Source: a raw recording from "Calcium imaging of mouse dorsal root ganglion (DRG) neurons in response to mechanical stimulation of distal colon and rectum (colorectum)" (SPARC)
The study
The authors remove mouse colorectum with its nerves and dorsal root ganglia (DRGs) still connected, and record which DRG neurons respond to mechanical stimulation (distension, mucosal shear) and then to chemicals applied to the colorectum.

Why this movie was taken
It is one of many recordings made to map responsive neurons across ganglia. It shows the L5 DRG of a male mouse (17.2 weeks, saline group), live ex vivo, widefield. VGLUT2 sensory neurons express GCaMP6f (brighter when calcium rises). The stimulus, read from the file name, is fluid flow along the colorectal lining; its onset is not recorded. "Lyr2" is unexplained. Top panel: fluorescence, reduced in size. Bottom panel: the same field aligned, showing each spot's rise over baseline relative to its surroundings (black none, white 4%), lightly smoothed in space and time. It hides whole-field changes; focus shifts, movement, debris or dust can light it up. 175 frames, one kept in 12, span about 35 s (timed from this mouse's other recordings), so brief events can be missed. Scale unknown. Few neurons in a ganglion serve the colon; the recording was not chosen for its content and may be uneventful.

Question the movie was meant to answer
Do any neurons in this ganglion change their calcium signal during mucosal shear, and if so which and when?

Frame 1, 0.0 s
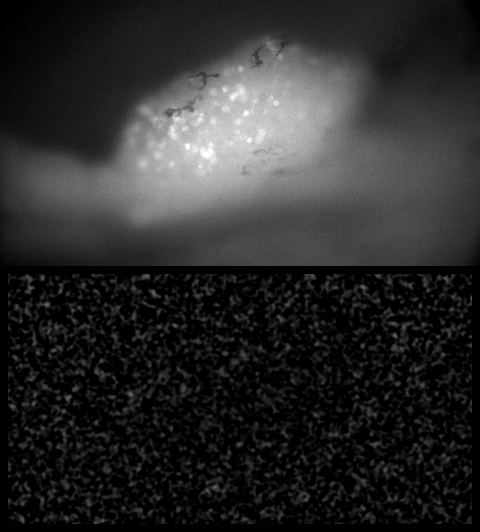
The L5 dorsal root ganglion holds the cell bodies of sensory neurons. Each sends one axon that splits, one branch running to peripheral tissue and the other to the spinal cord. Most L5 neurons serve the hindlimb and skin, so few, if any, should reach the colorectum: in an earlier study with this kind of preparation, only 7 of 791 colorectal afferents lay in L5, and all seven answered strong distension rather than flow [PMC6513768]. Fluid moving along the mucosa would deform any endings there, and sufficiently strong deformation opens mechanosensitive channels and triggers spikes. Spikes that invade the soma open voltage-gated calcium channels, and GCaMP6f then brightens within a fraction of a second and returns to baseline in about 1-2 s in these somata [PMC6513768]. The experiment asks which somata do this during shear.

At this moment the ganglion appears quiet. Dozens of round VGLUT2 somata stand out in one part of it, but their steady brightness reflects reporter level, resting calcium and depth as well as activity, so a bright cell is not necessarily a firing one. The paler remainder probably contains axons, deeper neurons and out-of-focus light. Dark branching marks on the surface are probably pigment cells, which would hide neurons beneath them. The rise-over-baseline map shows weak speckle, a little stronger outside the ganglion where less light makes it noisier, and no soma shows a calcium rise clearly distinguishable from it. Whether flow has begun is unknown.

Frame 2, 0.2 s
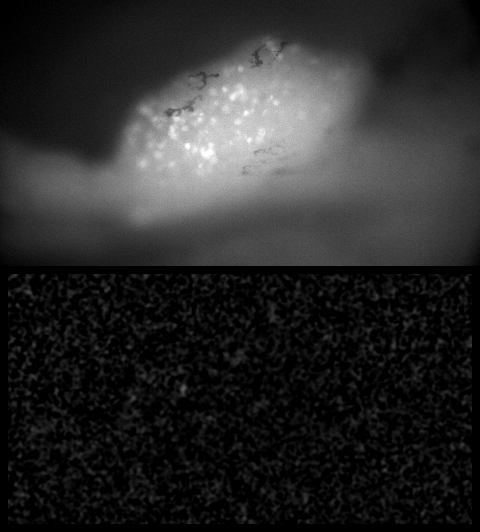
The ganglion as a whole stays quiet, but one small spot among the VGLUT2 somata, close to the pigmented marks, now stands slightly above the speckle. It was already faintly present at the start, so this is a small strengthening in one place, well below the 4% ceiling. Smoothing in time links the two frames, so they are not independent evidence.

If the spot is a neuron, spikes reaching its soma could have let in enough calcium to brighten GCaMP6f this weakly, and it may have been active before the recording began. The spot is slightly elongated, but two frames are too few to read its shape. A tiny shift of a bright cell or a pigment edge would brighten one side and darken the other; no dark partner stands clear of the noise here, although the spot lies on a brightness gradient where movement could matter. A brief burst should fade within a second or two, so the next frames will test it. No other neuron shows a convincing rise, and nothing here ties the spot to mucosal flow.

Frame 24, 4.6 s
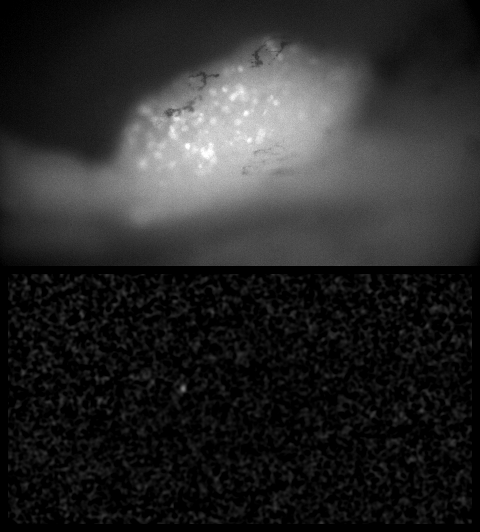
One small spot among the VGLUT2 somata near the pigment holds a weak rise for over four seconds, while the rest of the ganglion stays quiet. It brightened slightly within the first second, then stayed in place at roughly half the 4% ceiling, with no clear climb or decay. It is compact, a little smaller than most of the visible somata, and no darkened patch accompanies it, as a sideways shift of a bright cell would produce.

A single brief burst should have faded by now. If this is a neuron, it is probably firing repeatedly at a low rate, or its resting calcium is raised. A change in focus should alter the brighter somata next to it at least as much, yet they stay within about half a percent, so focus explains it poorly. A baseline set by a dimmer period would still exaggerate how active the cell is. Because the spot was faintly there from the start and flow onset is unknown, nothing marks this as a shear response. No other soma rises convincingly above the speckle.

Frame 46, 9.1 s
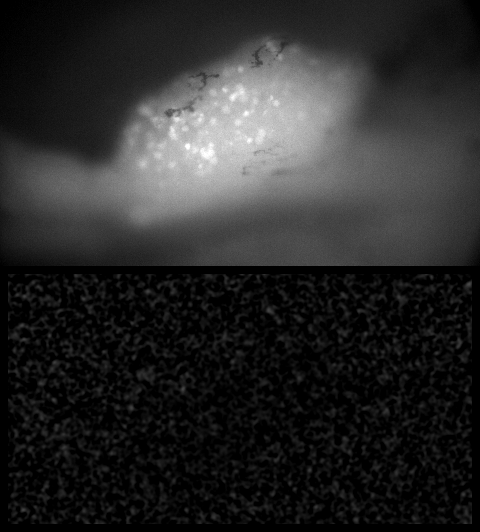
The one spot that stood out among the VGLUT2 somata is losing its weak signal, and the ganglion is returning to apparent quiet. The spot fades unevenly over about four seconds without moving, and is now barely above the speckle. If it is a neuron, its calcium is probably falling as firing slows or stops and pumps and mitochondria clear the ion.

The decline is slower than GCaMP6f's own recovery of 1-2 s, so it would reflect tapering spikes or slow clearance from the soma. The brighter somata beside it do not fade with it, which argues against focus drift. Local bleaching could look similar here, but in another flow recording of this ganglion, focused at a slightly different level, a spot at the same place rose slowly instead. A small neuron whose calcium drifts over many seconds therefore fits best, although such slow change need not be driven by flow.

A faint, broader patch near the pigmented edge of the ganglion comes and goes at about the level of the speckle, too diffuse to assign to one soma. No other neuron rises convincingly, so there is still no identifiable shear response.

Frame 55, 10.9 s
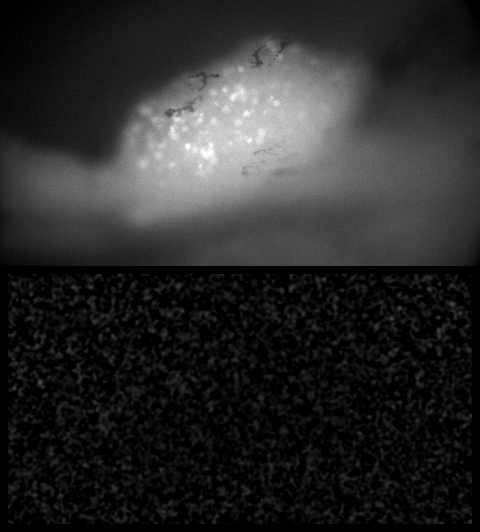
The ganglion stays near rest over these two seconds, with no new VGLUT2 soma showing a calcium rise that stands clear of the speckle. The one candidate spot near the pigment sinks into the speckle, returns faintly in the same place for a few tenths of a second around 10.1-10.3 s, then is nearly lost again by 10.9 s.

A neuron firing an occasional spike could do this, since each small calcium influx would be cleared before the next. But the signal is now so close to the noise that the flicker may be only noise riding on the slow decline that began around 5 s. Its narrow, upright outline at 10.1-10.3 s cannot be read as a cell shape or as movement at this strength. The slow loss of calcium in one small neuron remains the simpler reading.

The diffuse patch near the pigmented edge also comes and goes without settling on one cell. Silence here cannot be called failure to respond to shear, because flow may not have begun.

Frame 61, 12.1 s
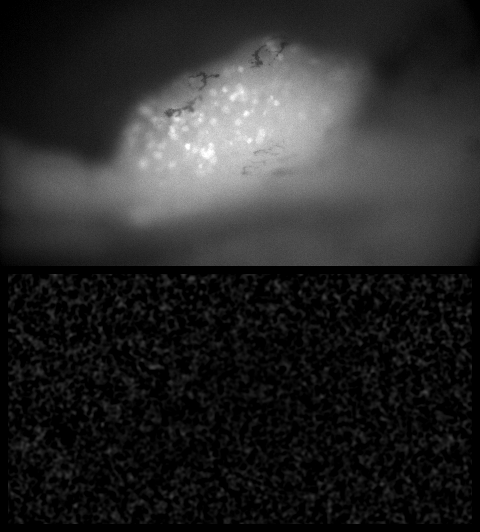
The ganglion remains at rest, and no VGLUT2 soma shows a calcium rise that fills a cell and outlasts the noise. The earlier candidate near the pigment does not return as a distinct spot, so nothing here supports repeated firing in that neuron.

The one new feature is a thin streak beside the pigment at the ganglion's margin, faint at 11.9 s and slightly clearer at 12.1 s, still well below the 4% ceiling. Calcium entering during spikes should brighten a rounded cell body, whereas this is a narrow bar with darker tissue beneath it. A small shift of the pigment or ganglion edge probably explains it better than firing, although a neuron partly hidden by pigment could also look elongated. Temporal smoothing links the two sightings, so its persistence is weak evidence. A growing, rounder signal would favour a neuron; for now no shear response can be identified.

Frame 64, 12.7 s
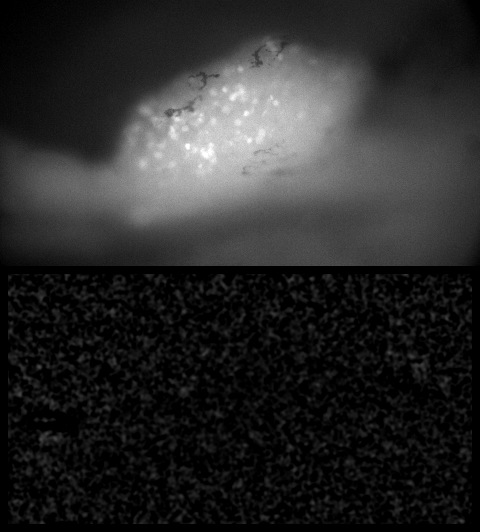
The ganglion stays at rest. The streak by the pigment weakens at 12.3 s and is gone by 12.5 s without rounding out into a cell body, so it still fits a slight tissue shift better than calcium entry into a neuron.

The clearest change lies outside the soma-rich region. From 12.3 s, a dark patch crossed by thin bright bars appears at the border of the pale tissue beside the ganglion, probably nerve or connective tissue. No VGLUT2 somata are visible there, and calcium in a neuron would not produce such paired dark and bright bands. A moving tissue edge or something drifting past is more likely. If the tissue did move, flow or handling could be tugging on it, but nothing here establishes that flow has begun.

Among the somata near the pigment, a faint, rounder patch appears at 12.5-12.7 s. It lies where the earlier candidate was, so it is probably that same small neuron, with calcium still slightly raised as it declines, rather than a new cell becoming active. It barely exceeds the speckle and smoothing links the two sightings, so it is not evidence of a fresh burst.

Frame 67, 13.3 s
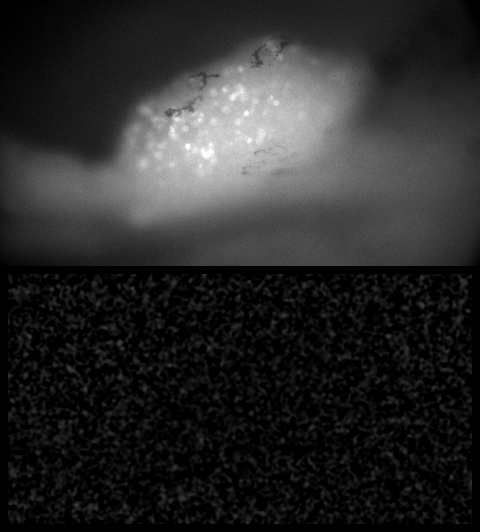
The ganglion remains at rest, and the tissue beside it settles back to its baseline appearance. At the border of the pale tissue, the dark patch and its thin bars are mostly gone by 12.9 s. The brighter area next to them lingers, fades by 13.1 s and is lost by 13.3 s. The whole disturbance lasted about a second and left nothing behind, which fits a brief shift that recovered, or something drifting past, better than a lasting displacement. If flow or handling tugged on the tissue, the pull was short and did not visibly excite any soma.

The faint patch at the earlier candidate's site near the pigment is no longer distinct at 12.9 s. A loss this quick is mostly noise around a weak signal that is slowly falling, because GCaMP6f itself needs a second or two to recover in these somata. It says little about whether that neuron is still firing. No shear response can be identified.

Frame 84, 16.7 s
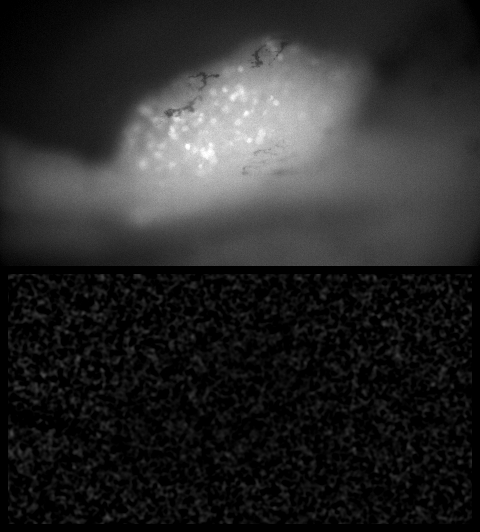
The ganglion remains near rest for these three and a half seconds, and no new VGLUT2 soma shows a calcium rise above the speckle. The earlier candidate near the pigment is faintly visible again at 14.1-14.3 s and then sinks back, which fits a weak signal still falling slowly better than a fresh burst.

The change that stands out most lies in the pale tissue beside the ganglion, where no somata are visible. A faint brightening near its border at 13.9 s does not last. A dark area returns there at 15.7 s and a clearer, irregular bright patch at 15.9-16.1 s; by 16.7 s this has given way to a dark area with diffuse mottling beside it. Calcium in a neuron should brighten one fixed cell and then fade, whereas this signal changes shape and pairs bright with dark. The tissue edge is probably shifting, or something is drifting past. This resembles the disturbance near 12.3 s, so that may not have been an isolated event. Flow or gut movement might tug on the tissue, but neither is shown here, and no soma visibly responds.

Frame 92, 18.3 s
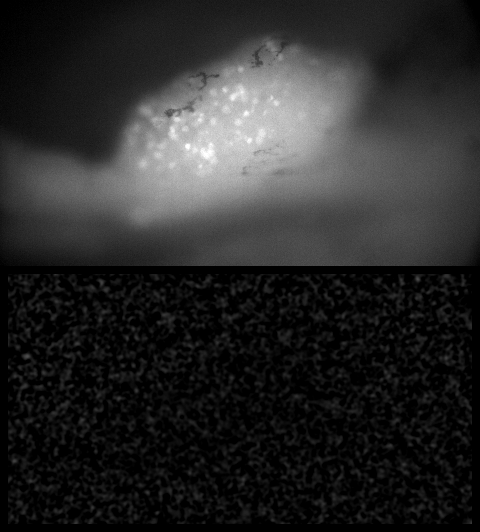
The ganglion stays at rest, with no VGLUT2 soma showing a calcium rise that fills a cell and persists from one moment to the next. The earlier candidate near the pigment no longer stands out from the speckle, so any remaining calcium rise there is too small to follow.

The tissue beside the ganglion settles again: the dark area and mottling at its border are fainter at 16.9 s and gone by 17.3 s. As after the 12.3 s disturbance, nothing lasting remains, which suits a brief tissue shift or passing material better than a calcium signal. No soma brightens in the following second, so if the tissue was tugged, it did not visibly excite these neurons.

The speckle is somewhat weaker over the bright somata, probably because more light gives less relative noise. A modest, sustained rise should therefore be easier to see there, making this quiet more informative for surface cells. Deep or pigment-covered neurons and single spikes could still be missed, and flow may not have begun.

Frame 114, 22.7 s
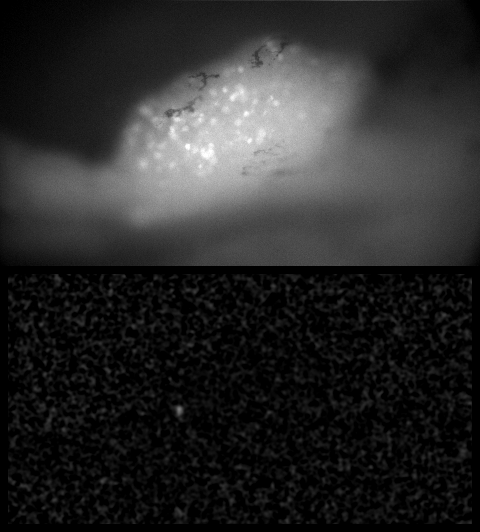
One neuron in the soma-rich part of the ganglion probably begins firing, giving the strongest candidate calcium response so far. Among the bright VGLUT2 somata, some way in from the pigment, a compact spot first emerges at 18.5 s, is faint until about 19.1 s, clear by 19.5 s and strongest near 20.1 s. It stays at roughly half the 4% ceiling through 21.3 s, dips at 21.9 s and recovers by 22.3-22.7 s. At rest this cell is no brighter than the tissue around it, so it probably carries little reporter or lies a little deep.

The spot is about the size of a soma, stays in place and has no dark partner. The ganglion's edge shifts slightly at 19.3-19.7 s, but the spot appeared earlier and outlasts it, and the brighter somata nearby do not change, so calcium entry explains it better than movement or focus. One spike should fade within a second or two; a rise lasting over three seconds suggests repeated spikes, with calcium entering about as fast as it is cleared. The dip and recovery may mark a pause and renewed firing.

The other somata stay quiet, as expected if few serve the colon. A slowly adapting shear-sensitive afferent would fit, but so would spontaneous firing, because flow onset is unknown.

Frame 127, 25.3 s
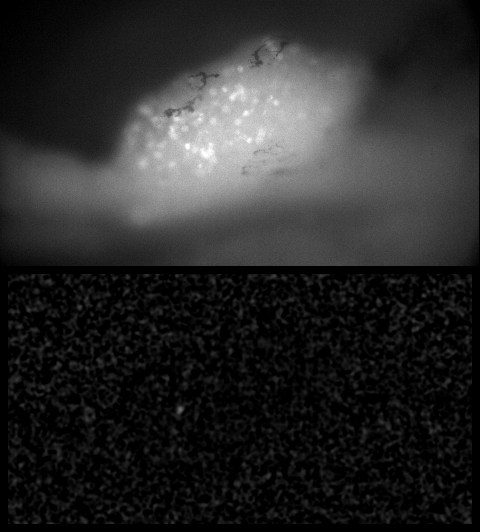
The same neuron among the bright VGLUT2 somata probably keeps firing, so its calcium has now stayed raised for nearly seven seconds. Its signal weakens at 23.5 s, is strongest and roundest at 24.1 s, then eases and remains clear at 25.3 s, still well below the 4% ceiling. GCaMP6f should fade within a second or two of a single burst, so repeated spikes probably keep replacing the calcium that pumps remove. The ups and downs could reflect clustered spikes, but they are too close to the speckle to read a firing pattern from them.

The spot stays fixed, and the brighter somata beside it do not change with it. A focus change or tissue shift should affect them at least as much, so movement is unlikely. Slow, sustained firing fits a slowly adapting afferent, but spontaneous activity remains possible because neither flow onset nor a colonic connection is shown. No other soma joins in, so any response is confined to this one visible neuron.

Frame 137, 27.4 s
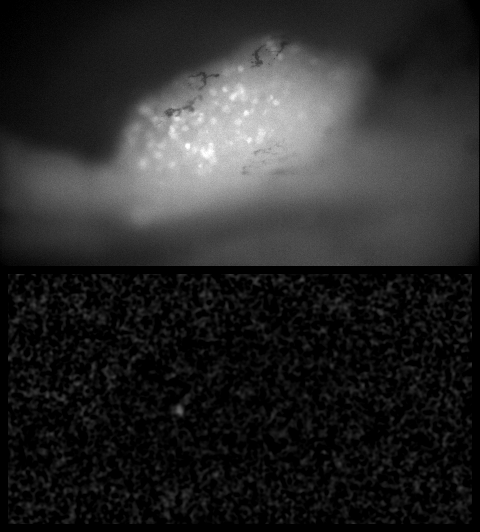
The candidate neuron among the bright VGLUT2 somata probably pauses and then fires again. Its calcium signal is strong at 25.7-25.9 s, weaker at 26.4 s and nearly lost in the speckle at 26.6-26.8 s, then returns in the same place at 27.0 s and is clear by 27.4 s, still well below the 4% ceiling. A fall over roughly a second is about what GCaMP6f would show if spikes stopped and pumps cleared the calcium; the renewed rise would need fresh spikes to let more in.

This dip is deeper than the earlier ones, so irregular or clustered firing now fits better than the steady calcium rise I described at 25.3 s. A brief focus wobble could also dim a cell, but the brighter neighbours do not dim or recover with it. No other soma joins in. Interrupted firing could come from a shear-sensitive afferent or from spontaneous activity, and without the flow onset these cannot be separated.

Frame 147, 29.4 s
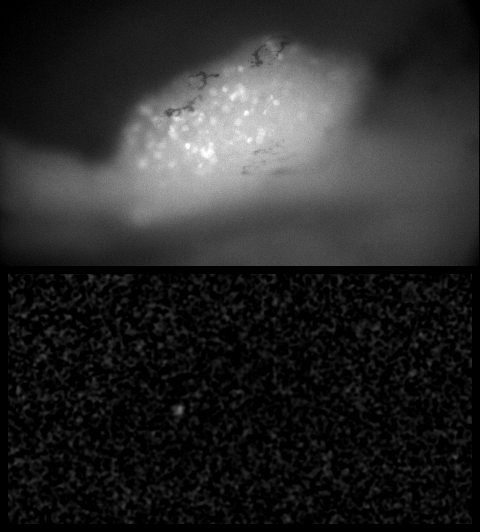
The candidate neuron probably stops firing for about a second and then starts again. The spot is clear at 27.4 s, lost in the speckle by 27.8 s and still absent at 28.4 s. It returns in the same place at 28.8 s, is strongest at 29.0 s and remains clear at 29.4 s.

The fall takes roughly half a second, with a time constant near 0.3 s. That is quick, but possible for GCaMP6f, which recovers within 1-2 s in DRG somata [PMC6513768], especially when a small signal soon sinks into the noise. Renewed spikes could bring calcium back as fast as it returns here. During the gap, a thin streak appears along the pigment nearby, with darker tissue beneath it by 28.4 s, so the tissue may have shifted slightly. But the brighter somata beside the candidate stay within about half a percent, and a shift this small should hardly alter a cell that barely differs from its surroundings at rest. A pause in firing therefore explains the gap better than movement or focus. No other soma joins in, and no link to shear is shown.

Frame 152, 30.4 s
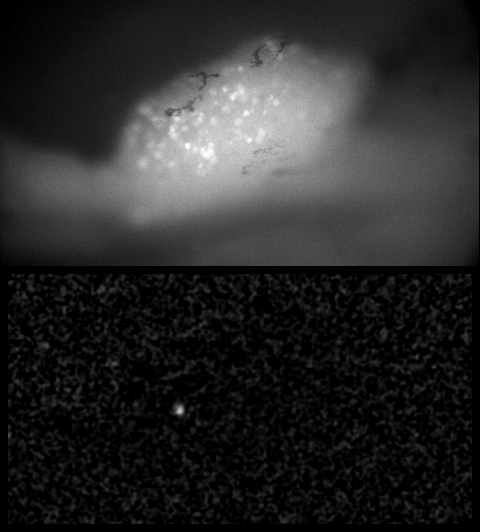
The candidate neuron probably fires faster now, as its calcium signal climbs to the highest level so far. Its spot changes little from 29.4 to 29.6 s, then sharpens and strengthens through 30.4 s, when its centre approaches the 4% ceiling. Spikes arriving faster than pumps can clear the calcium would build it up this way over about a second, whereas a single spike should peak sooner and then fade.

The spot stays fixed, compact and without a dark partner, while the brighter neighbours do not rise with it. This strengthens the case for one active soma. A faint streak returns along the pigment by 30.4 s, so the tissue may shift slightly, but far too little to produce a signal this large. The same kind of streak was there while the cell was dark at 28 s, so it does not track the neuron in either direction.

No other soma joins in. Stronger drive from a shear-sensitive ending would fit, as would a spontaneous burst, because flow onset is unknown.

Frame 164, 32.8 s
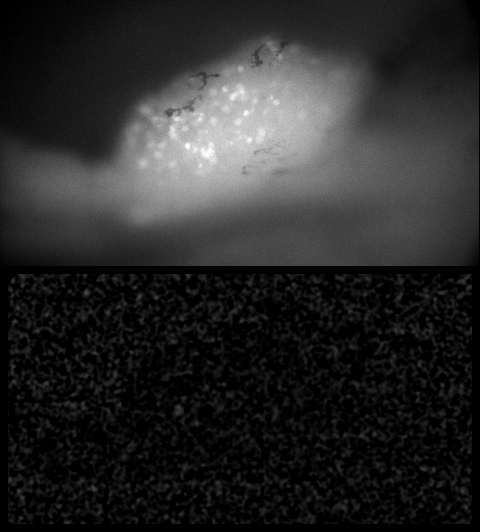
The candidate neuron probably slows or stops firing, and its calcium falls back toward baseline. Its signal is at or near its highest at 30.8 s, eases by 31.2 s, holds at roughly that level to 31.8 s, then weakens through 32.0 and 32.4 s and is barely above the speckle at 32.8 s. With spikes ending, pumps and other clearance would remove the calcium and GCaMP6f would dim over a second or so. The brief hold suggests a few late spikes, though it is close to the noise.

Once the final drop begins, most of the signal goes in under a second, with a time constant near half a second. That is similar to the falls near 26 and 27.6 s, as expected if each marks the same clearance of calcium after spikes stop. A faint streak remains along the pigment at 32.8 s although the spot has nearly gone, so slight movement there does not explain the neuron's signal, and the neighbouring somata show no defocus.

No other soma joins in. The end of shear, adaptation or the end of a spontaneous burst would each fit, because flow timing is unknown.

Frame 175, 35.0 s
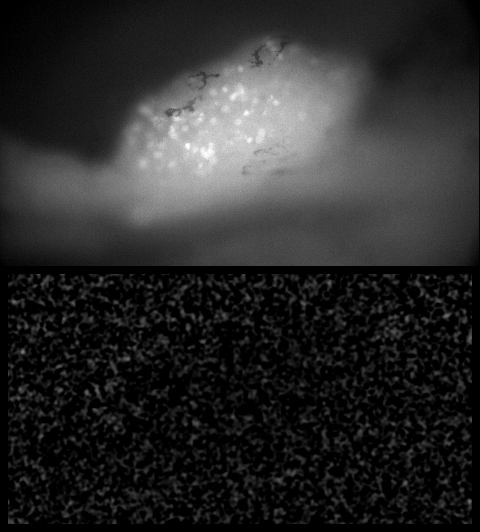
The candidate neuron falls silent, or fires too little to detect, through the end of the recording. Its last trace at 32.8 s is lost in the speckle by 33.2 s and does not return, as expected if spikes stop and pumps finish clearing the calcium.

The ganglion probably shifts slightly at the same time. Patches appear along its margin at 33.2 s, become an irregular band with darker tissue on its inner side by 33.6-33.8 s, then mostly fade by 34.2 s. The dark patch with thin bars at the border of the tissue beside the ganglion also returns at 33.2-34.0 s, so both edges probably moved together. Bands following tissue edges suit movement better than neurons firing. Movement is unlikely to have hidden the candidate, because its decline began earlier and the spot stays absent as the bands fade. Stronger speckle everywhere at 35.0 s is probably noise and makes weak activity harder to exclude.

Overall, one VGLUT2 neuron probably raised its calcium from about 18.5 to 33 s, with interruptions. Without the flow onset, it remains a candidate shear responder rather than an identified one.

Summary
L5 sensory neurons send one axon branch to peripheral tissue and another to the spinal cord. Flow that deforms a colorectal ending can open mechanosensitive channels and trigger spikes; those invading the soma admit calcium, and GCaMP6f brightens. In this movie most visible VGLUT2 somata stayed quiet for 35 s. A small, weak spot near the pigment, present from the start, faded into the speckle by about 9 s with faint returns to 14.3 s; one small neuron slowly losing calcium explains it better than movement, because neighbouring somata did not change. Brief disturbances at 12.3-13.3 s and 15.7-17.3 s lay in tissue beside the ganglion, with no soma visibly responding. One compact, soma-sized spot then emerged at 18.5 s, fluctuated, vanished at 27.8-28.4 s, peaked around 30.4-30.8 s near the 4% ceiling, and was lost by 33.2 s. Repeated spikes in one neuron, with calcium cleared as firing slowed, probably explain it. Margin movement at 33.2-34.2 s followed the start of its decline.

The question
The movie answers partly. One neuron among the bright VGLUT2 somata probably changed its calcium signal, from about 18.5 to 33 s with interruptions. The spot is absent at 0.0, 10.9 and 16.7 s, clear at 19.5-21.3, 24.1-25.9, 27.4 and 29.0-30.8 s, and gone at 35.0 s. Its fixed place, soma size, falls at roughly GCaMP6f's speed and unchanged brighter neighbours support a calcium signal over movement or focus. A second, smaller candidate only declined from the start. No other soma rose convincingly. Whether shear caused either change cannot be decided, because flow onset is unknown and no colonic connection is shown. An earlier study found only 7 of 791 colorectal afferents in L5, none flow-sensitive [PMC6513768], so spontaneous activity is a serious alternative. Deep or pigment-covered cells and single spikes could be missed.

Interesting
1. The main candidate's signal waxed and waned for about 14 s, each fall taking about a second or less. This suggests clustered spikes with pauses, perhaps from a slowly adapting ending. Confidence is fairly high that it was active, moderate for the pauses, low for the cause. Its site stayed flat in a distension recording and in another flow recording of this ganglion, though the latter was focused differently. Analysing every raw frame and repeating timed flow at one focus would test this.

2. The signal peaked late, then faded within about two to three seconds. Firing may have accelerated before drive ended, the ending adapted, or a spontaneous burst stopped. I am fairly sure of the time course, unsure of the cause. Logged flow steps of different lengths, with no-flow controls, would separate these.

3. The small spot near the pigment fell slowly here, and a spot at the same place rose slowly late in the other flow recording. One neuron may carry calcium changes lasting tens of seconds, slower than spikes alone would give, with or without flow. Confidence is moderate that it is a neuron, low for any link to shear. Long recordings before, during and after timed flow would test it.

